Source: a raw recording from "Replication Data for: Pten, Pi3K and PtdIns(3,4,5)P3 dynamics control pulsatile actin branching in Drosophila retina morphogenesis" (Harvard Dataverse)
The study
The authors film living Drosophila retinas (pupal is inferred; exact age not recorded) and compare wild-type eyes with eyes altered in Pten, Pi3K or Rac. Pi3K makes the membrane lipid PIP3 and Pten removes it. In general, each ommatidium has four cone cells inside two primary pigment cells, surrounded by lattice cells and bristles.

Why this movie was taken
It is one of six ablation movies, three from one wild-type eye and three from one pten3 mutant eye, collected so that the response to cutting a cell contact can be compared between genotypes. This is the third cut in the pten3 eye (EGUF method); cuts were about 2 min apart, so earlier ones may be in view. Grey is alpha-Catenin::Venus, marking adherens junctions, seen face-on. Single confocal plane, cropped, smoothed, enlarged 2x, fixed contrast; 0.050 µm per pixel. 120 frames, 0.5 s apart, 0 to 59.5 s (archive note; no timestamps). The time and place of the cut, and any pause for it, are not recorded; it is inferred to fall within the first few seconds. Graininess is photon noise; movement out of the plane cannot be followed.

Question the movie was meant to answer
After one contact is cut in a pten3 mutant eye, do the junctions nearby change in position, shape or brightness, and if so where and how fast?

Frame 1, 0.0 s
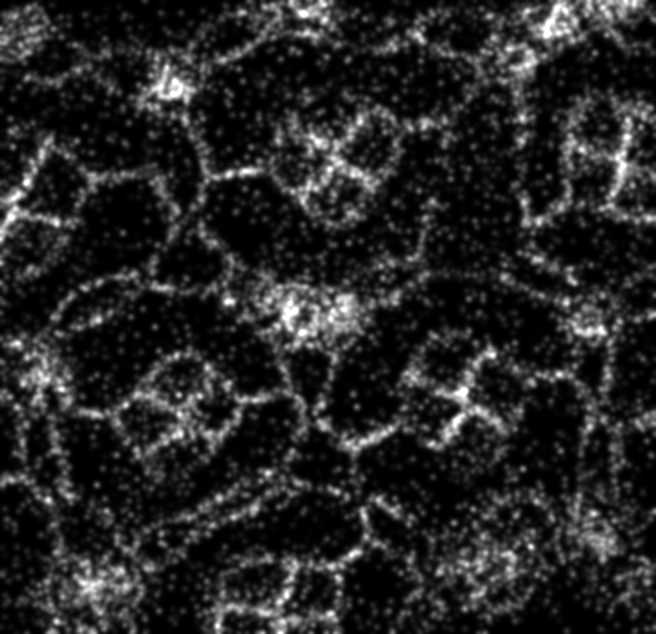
This is a sheet of retinal epithelium in which neighbouring cells grip one another through adherens junctions. At these junctions alpha-Catenin couples the cadherin complexes to cortical actin, so the Venus tag outlines the apical cell borders. Several ommatidia are in view. In each, a quartet of cone cells sits inside two primary pigment cells, whose shared contacts run as short, strong lines from the quartet outward. Narrow lattice cells separate the units, and the dense alpha-Catenin clusters at some corners are probably bristle groups.

Myosin contraction normally shortens such contacts, while adhesion and actin-driven protrusion lengthen them. Loss of Pten should let PIP3 accumulate, which could shift this balance through Rac and branched actin, although neither lipid nor actin is visible here. Cutting one contact tests the balance: if the contact carries tension, its ends should spring apart within seconds, with an initial speed that scales with the tension (PMC10366990).

Most of the network is connected, but the tissue already carries one wound. Between the upper central ommatidium and one neighbour, the lattice has spread to about 4 µm with no contact across it, and its flanking borders have gaps in alpha-Catenin. This is where the eye's second cut opened. Elsewhere the central cone-cell and primary–primary contacts are rich in alpha-Catenin, whereas lattice and outer cone borders are fainter and look broken, largely because few photons sample them in one frame. One still image cannot reveal tension.

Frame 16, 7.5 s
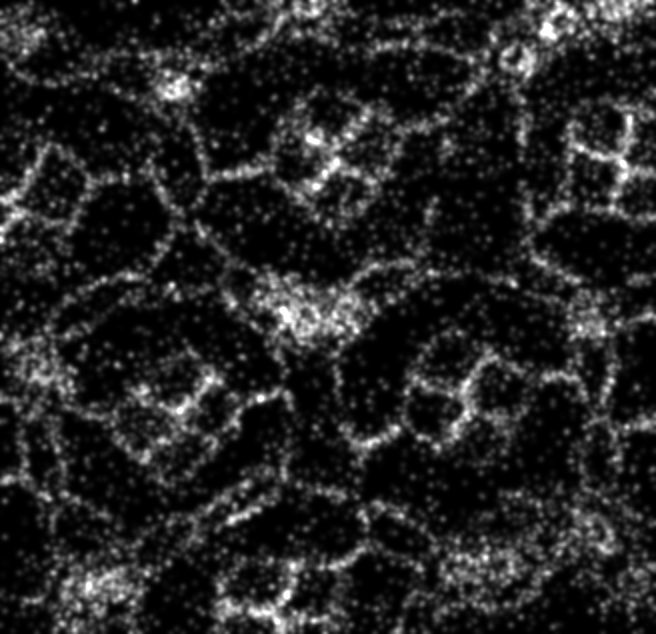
The lattice has just released stored tension. Below the central bristle cluster, two lattice cells met at a narrow waist, with primary pigment cells of neighbouring ommatidia pressing in from both sides. The waist is still closed at 2.0 s; from 2.5 s its sides spring apart and no alpha-Catenin joins the two lattice cells. This is probably the cut contact. The flanking borders go from about 1.0 µm apart to 1.8 µm by about 3 s, 2.4 µm by 4 to 4.5 s and 2.6 µm by 7.5 s, so the opening slows but has not stopped.

Bleaching alone would not move the ends, so the contact was probably pulling the flanking primary cells inward, by actomyosin contraction at the junction. The fast start and slow finish fit elastic recoil against viscous drag, too quick for new actin growth to be the main cause. The strain reaches past the borders: each flanking cone quartet moves about 0.1 µm away from the cut without changing its arrangement, while the pinched waist farther up stays narrow. Both flanking borders also lose alpha-Catenin over about 1 µm where the contact used to meet them, through junction rupture or direct laser damage. This cut alone cannot show whether losing Pten altered the tension.

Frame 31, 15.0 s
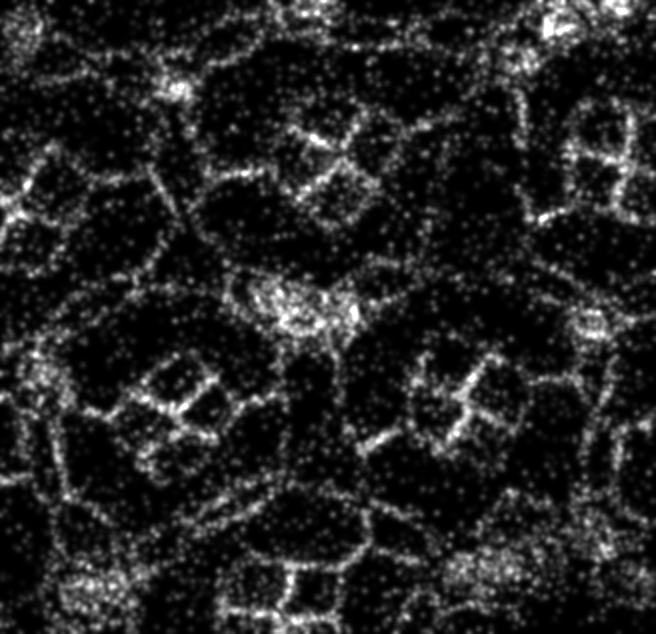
The lattice is still yielding, but slowly. From 7.5 to 15.0 s the primary pigment cell borders on either side of the opening drift from about 2.6 to 2.9 µm apart, and the cone quartets behind them move a little farther out. The fast elastic recoil is therefore over, and a slower, creep-like relaxation has taken its place, as expected when cortex and adhesions behave viscoelastically. Cut cells losing their own contractility could give the same slow widening.

The lattice cells have not visibly repaired their contact: no lasting alpha-Catenin line spans the gap, and the borders do not draw back together. In other epithelia, actomyosin recruitment and junction rebuilding commonly take tens of seconds to minutes, so this does not show that Pten loss blocks repair. The lattice waist farther up remains pinched and the cone quartets keep their arrangement, so tension there has not visibly collapsed. The bristle group's shifting texture shows no sustained gain of alpha-Catenin.

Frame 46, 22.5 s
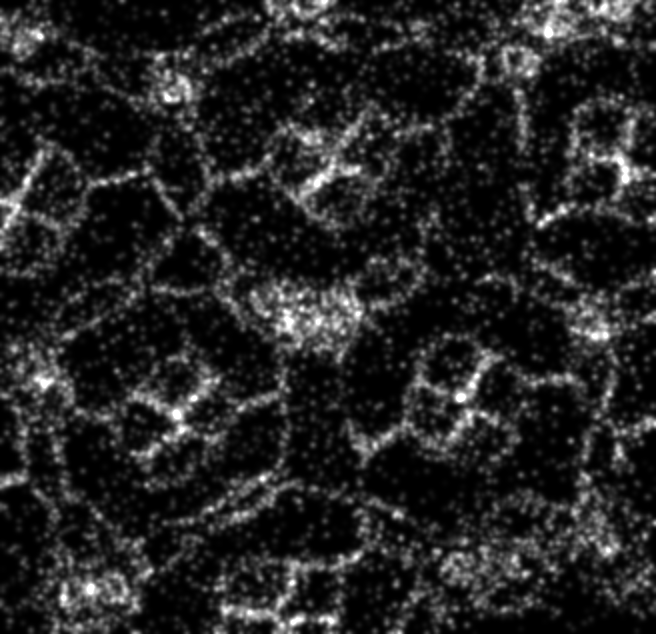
The lattice keeps creeping open, more slowly than before. From 15.0 to 22.5 s, the primary pigment cell borders flanking the opening move from about 2.9 to 3.1–3.2 µm apart, and the lattice cells below the bristle group rebuild no lasting alpha-Catenin contact between them. Widening that decelerates like this suggests the neighbours' cortex and adhesions yield under leftover pull while increasingly resisting it. Renewed myosin contraction opposing the pull could also slow it, and myosin is not visible here.

Both flanking borders keep their gap of about 1 µm in alpha-Catenin where the lost contact used to attach, so the primary cells have not refilled that stretch of junction. The narrow lattice waist farther up keeps its pinched form, and its frame-to-frame changes are no larger than photon noise would give, so there is no sign of tension loss spreading to it. The cone quartets keep their contacts, and their bright spots come and go with photon noise.

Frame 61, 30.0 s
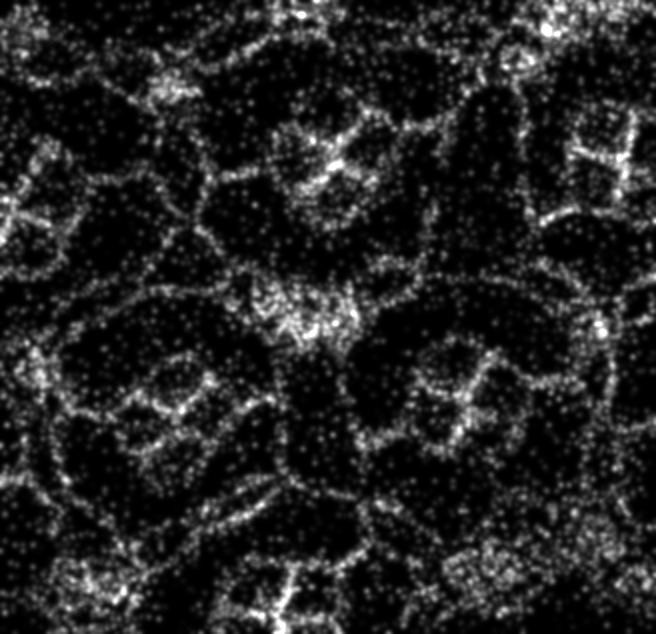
The lattice comes close to a new mechanical balance as its slow creep dies away. Between 22.5 and 30.0 s the primary pigment cells on either side of the opening stand about 3.3 µm apart, having gained only 0.1 to 0.2 µm, and the lattice cells between them form no lasting alpha-Catenin bridge. Creep that fades without reversing favours elastic resistance from the neighbouring cortex and adhesions once the yielding parts have relaxed, though slow myosin-driven closure could still be too small to detect.

The intact lattice waist farther up serves as an internal comparison. It stays pinched, with no parting beyond photon noise. That waist is probably still held by its own contractile junction, so the released tension has not visibly loosened it.

The cone quartets swap no neighbours, and neither they nor the bristle group steadily gain or lose alpha-Catenin, so there is no sign yet of a wider adhesive response.

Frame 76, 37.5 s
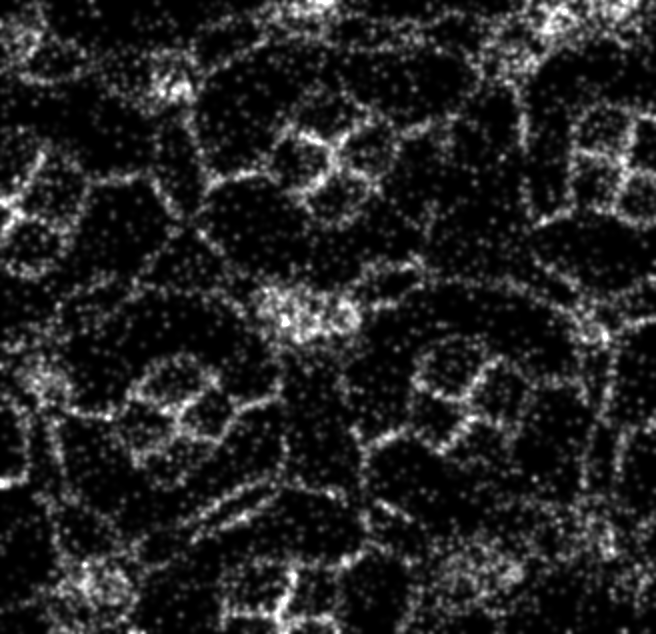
The lattice has settled into its post-recoil balance, with no visible progress toward closing or widening. The primary pigment cell borders just below the bristle group remain about 3.4 µm apart from 30.0 to 37.5 s, and no alpha-Catenin line lasts between the lattice cells they flank.

The primary–primary contacts on both sides still run into these flanking borders, so the primary cells appear to have kept their own junctions after the neighbouring contact was lost. Those contacts probably help anchor the borders and resist further spreading, although their tension was not tested here. Most of each flank only flickers with photon noise, but the stretch of about 1 µm where the lost contact attached stays nearly empty of alpha-Catenin on both sides, so junctional protein has not flowed in to fill it.

The upper lattice waist keeps its pinched form, and the cone quartets hold their arrangement. The bristle group shows no sustained gain of alpha-Catenin, so any slower repair or PIP3-driven actin response has not produced a detectable junctional change.

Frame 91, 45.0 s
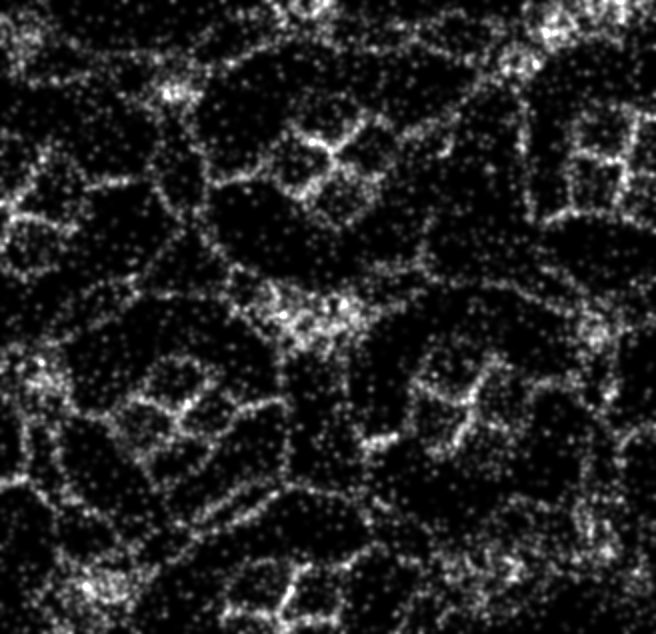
The lattice remains mechanically settled, with no detectable repair. The primary pigment cell borders below the bristle group stay about 3.3 µm apart through 45.0 s, and the lattice cells between them build no lasting alpha-Catenin line. The primary–primary contacts still meet both borders, so this part of the tissue keeps its attachments while bearing the altered balance of forces.

One cone–cone contact in the upper ommatidium looks weak at 41.0 s, but the dip is within the usual scatter between single frames and the quartet's pattern is unchanged over the interval. The cone cells are therefore not losing and rebuilding a junction, and they keep their partners.

The upper lattice waist stays pinched, with no tightening or loosening that stands out from photon noise. There is no clear sign of tension loss spreading from the cut.

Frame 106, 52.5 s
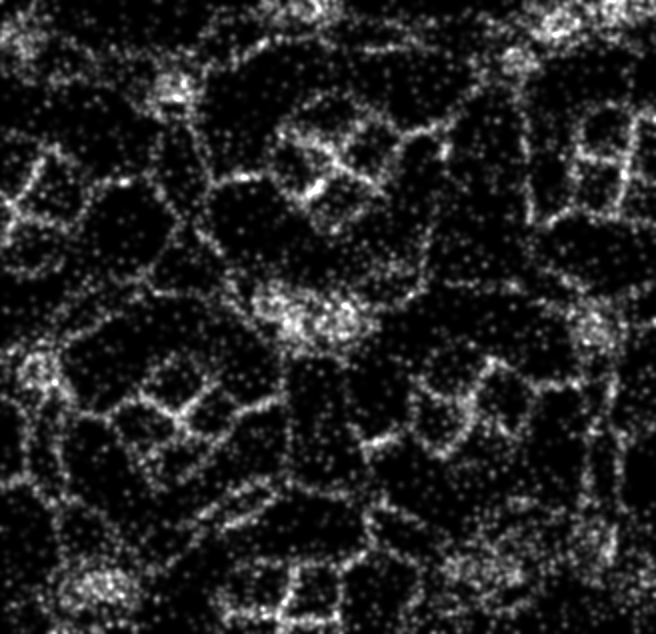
The lattice still holds its post-recoil balance, now about 50 s after the contact gave way. The primary pigment cell borders below the bristle group stay roughly 3.3 µm apart, and the lattice cells between them restore no lasting junction. A faint alpha-Catenin line edges the underside of the bristle group across the top of the opening. It is present throughout the interval and is probably the border between a lattice cell and the bristle group, so that side of the lattice cell has kept its junction and the line is not evidence of repair.

The intact upper waist stays pinched, so that junction has probably kept its contractile pull. The narrow lattice cell under the lower ommatidium also keeps its two close, parallel borders, which argues against slow relaxation spreading through the lattice. The cone contacts flicker without exchanging neighbours. Whether a wild-type lattice would settle in the same way needs the matching cuts.

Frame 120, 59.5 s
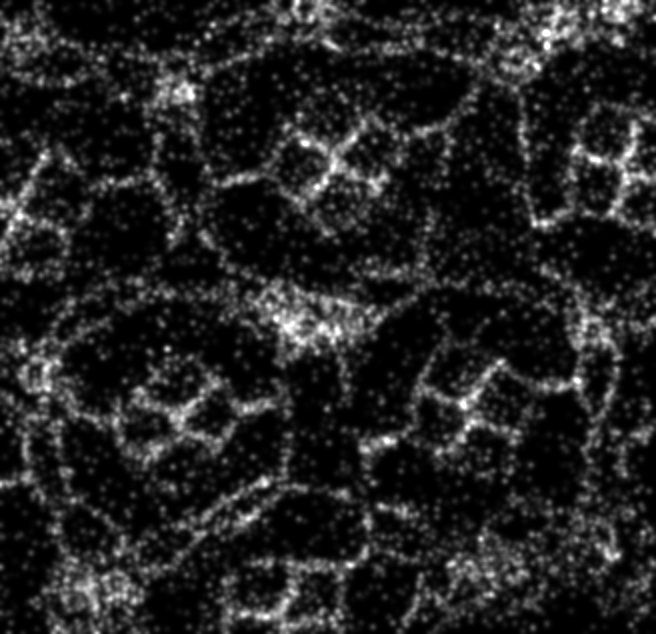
The lattice ends the minute in the state it reached about 25 to 30 s after the start: tension was released within seconds, relaxed further by slow creep, then held without visible repair. Through 59.5 s the primary pigment cell borders below the bristle group remain about 3.3 µm apart, and the lattice cells between them show no lasting alpha-Catenin contact. The early recoil was probably actomyosin tension dissipating against viscous drag, after which the neighbours' cortex and adhesions carried the load. Both flanking borders still lack alpha-Catenin over about 1 µm where the contact attached, so that junction has not been refilled.

The intact upper waist is still pinched, and the lattice cells beside the lower ommatidia keep both their borders. In the lower ommatidium next to the gap, central cone contacts dim at 58.5 s and recover within a second, without exchanging neighbours, as a single noisy frame would.

Beyond the opening, its flanks and the slight outward shift of the two flanking ommatidia, any junctional response is below detection here. Slower PIP3- or Rac-driven remodelling remains possible, and only the wild-type cuts can show whether Pten loss changed the recoil.

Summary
The retinal lattice is held in shape by contractile cell contacts balanced against adhesion and stiffness in neighbouring cells, and alpha-Catenin marks where that pull is transmitted. At 0 s, two lattice cells below the central bristle group met at a waist about 1 µm wide, with primary pigment cells from two ommatidia drawn in from either side. Between 2.0 and 2.5 s this contact, probably the cut one, gave way. The flanking borders stood 1.8 µm apart by about 3 s and 2.6 µm by 7.5 s, then crept to about 3.3 µm by 25 to 30 s. The primary cells' inward corners flattened into straighter borders, as expected if the contact had been pulling them in.

From 30.0 to 59.5 s the borders neither crept farther nor clearly closed, and no lasting alpha-Catenin line rejoined the lattice cells. The neighbours' cortex and junctions probably took up the load after a viscoelastic relaxation. Cone quartets kept their partners, the primary–primary contacts stayed attached, and the lattice waist farther up stayed pinched.

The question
Nearby junctions did change in position, shape and brightness. The response centred on the two primary cell borders flanking the lost contact, which separated by about 2.4 µm: roughly half within 2 s of the break, the rest over the next 20 to 25 s. The inner ends of the primary–primary contacts followed, about 1 µm farther apart in all, and each flanking cone quartet shifted about 0.2 µm outward. Comparing 0.0, 7.5, 15.0 and 30.0 s shows the opening grow; 45.0 and 59.5 s show it held. Alpha-Catenin disappeared from the lost contact and from about 1 µm of each flanking border where it had attached, and did not return. No other neighbouring junction showed a lasting gain or loss; small changes would be hidden by noise and focus.

The movie answers the question clearly for position and shape, and for brightness only beside the cut. It cannot show whether losing Pten altered the response, and the cut itself is inferred. Of the two wild-type cuts compared, one opened farther (about 1.4 to 5.1 µm) and was still widening at the end of its minute, the other opened visibly less, so the spread between cuts is too large for a verdict.

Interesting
1. The lattice between the upper central ommatidium and one neighbour (axis unknown) is already about 4 µm wide at 0 s, without a cross-contact. It is the eye's second cut, matched to the preceding movie, where that waist opens after about 20 s and reaches 3.4 µm by the end. It therefore widened by about another half micrometre between movies, and changes little here. Creep may continue beyond a minute at some cuts. High confidence in identity, moderate in the slow growth; test by filming one cut continuously for several minutes.

2. Both flanking primary cell borders keep a gap of about 1 µm in alpha-Catenin to the end, and so do the borders of the second cut, probably about two minutes old. Adhesion complexes may be slow to refill a damaged junction. High confidence in the gap, low in the cause, since laser damage or bleaching could produce it; compare with mild photobleaching of an uncut border and with a membrane marker.

3. The ends of the primary–primary contacts move less than half as far apart as the waist (about 1 versus 2.4 µm). These contacts may anchor the primary cells and limit recoil. Moderate confidence in the difference, low in the cause; cut one first, then the lattice contact, and compare recoil.

